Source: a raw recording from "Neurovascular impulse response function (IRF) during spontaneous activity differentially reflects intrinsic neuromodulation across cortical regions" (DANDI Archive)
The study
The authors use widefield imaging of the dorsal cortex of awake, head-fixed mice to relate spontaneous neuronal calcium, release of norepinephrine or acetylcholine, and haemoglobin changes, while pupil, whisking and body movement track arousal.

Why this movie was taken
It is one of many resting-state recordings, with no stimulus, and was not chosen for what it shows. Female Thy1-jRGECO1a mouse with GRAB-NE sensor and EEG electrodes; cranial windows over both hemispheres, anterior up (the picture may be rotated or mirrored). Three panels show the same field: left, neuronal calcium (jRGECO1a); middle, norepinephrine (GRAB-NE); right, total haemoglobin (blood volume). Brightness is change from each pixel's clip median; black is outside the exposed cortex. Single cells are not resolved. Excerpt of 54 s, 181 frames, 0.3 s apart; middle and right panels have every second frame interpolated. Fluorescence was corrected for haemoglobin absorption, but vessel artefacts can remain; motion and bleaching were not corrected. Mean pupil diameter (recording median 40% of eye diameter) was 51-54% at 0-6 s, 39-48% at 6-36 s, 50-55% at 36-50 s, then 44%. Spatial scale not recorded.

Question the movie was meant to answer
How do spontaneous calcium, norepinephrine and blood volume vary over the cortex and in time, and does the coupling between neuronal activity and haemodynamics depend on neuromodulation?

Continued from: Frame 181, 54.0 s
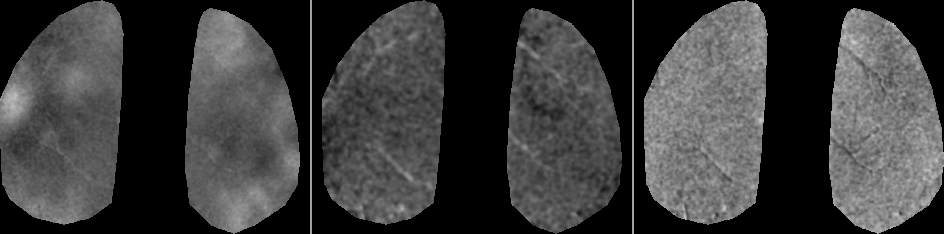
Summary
Thy1-expressing excitatory neurons fire in patches that change within fractions of a second. Arterioles add blood over about a second, and locus coeruleus axons release norepinephrine more diffusely. Calcium here was patchy and often bilateral but lopsided: central-medial at 2.4-3.0, 12.6-13.2, 30.0 and 33.0 s, paired lateral at 8.4-9.0, 10.5 and 18.9 s, posterior-lateral at 27.9 s, and lateral again at 51.0-52.5 s. Most bursts collapsed within about 0.3-1 s, and broad lows followed or surrounded several of them (15.6-16.2, 24.0, 27.3, 52.2 s). Blood volume often rose about a second after a burst, most locally at one lateral margin (9.6, 19.8 s) and at 46.2 s. It also swung almost uniformly across both hemispheres (25.8, 41.4 s). The norepinephrine signal was mostly even and tended to run opposite to blood volume. It averaged 0.6% above its median at 0-6 s and 0.5% below at 50-54 s, with no sustained rise when the pupil widened at 36-50 s. Many of its swings of 1-2% reversed within about a second (30.0-30.6, 40.2-41.4 s).

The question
The movie answers the first half fairly clearly and the second not at all. Calcium varies locally and fast, whereas blood volume and the norepinephrine signal are dominated by changes shared over the field. Coupling is local and partial: once the shared swings are removed, blood volume follows calcium at the same place by about 0.9-1.2 s (correlation about 0.37), but field-wide blood volume hardly follows field-wide calcium. Similar bursts gave unequal responses, and the 21.9 s burst gave no clear local one. Local and global haemodynamic components have also been separated in mouse visual cortex (PMC4922613). Dependence on norepinephrine cannot be read here. In a control mouse whose mutant sensor cannot respond to norepinephrine, the signal varies almost as much (SD 0.55% against 0.62%), and in other cortical imaging much of the GRAB response was explained by plain GFP (PMC12119086). Testing dependence needs many recordings, such controls, and manipulation of norepinephrine.

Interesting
1. Central-medial firing followed the mouse's movement, while lateral bursts did not. Averaged over two seconds, central-medial calcium in both hemispheres correlated with body movement (about 0.67), whereas lateral calcium did not (below 0.1) and was not raised with whisking. Central firing may be limb sensorimotor, with lateral bursts generated internally. Confidence is moderate, since the clip is short, averages hide brief movements, and the 30.0 s event came without raised movement. Frame-by-frame limb and whisker video would test it.

2. Strong lateral bursts sat among deep calcium lows (27.3, 52.2 s), and matching sites on the two sides fired together or about 0.3 s apart (8.4-8.7, 45.0-45.3 s), with different strength and duration. Feedforward inhibition or withdrawn thalamic drive could carve the lows, and shared or callosal drive could link the sides. I am confident in the pattern, not the cause. Imaging interneurons, recording thalamus and callosal silencing would test it; the EEG could show whether these are low-arousal events.

3. Blood volume sometimes rose broadly without strong, widespread firing before it (25.8 s). Systemic pressure, vasomotion or neuromodulation could pace it; breathing or brain movement, undersampled at 0.6 s, could also mimic it. Confidence is low about the cause. Recording respiration and blood pressure, using every original frame, and blocking local firing or adrenergic receptors would separate these.

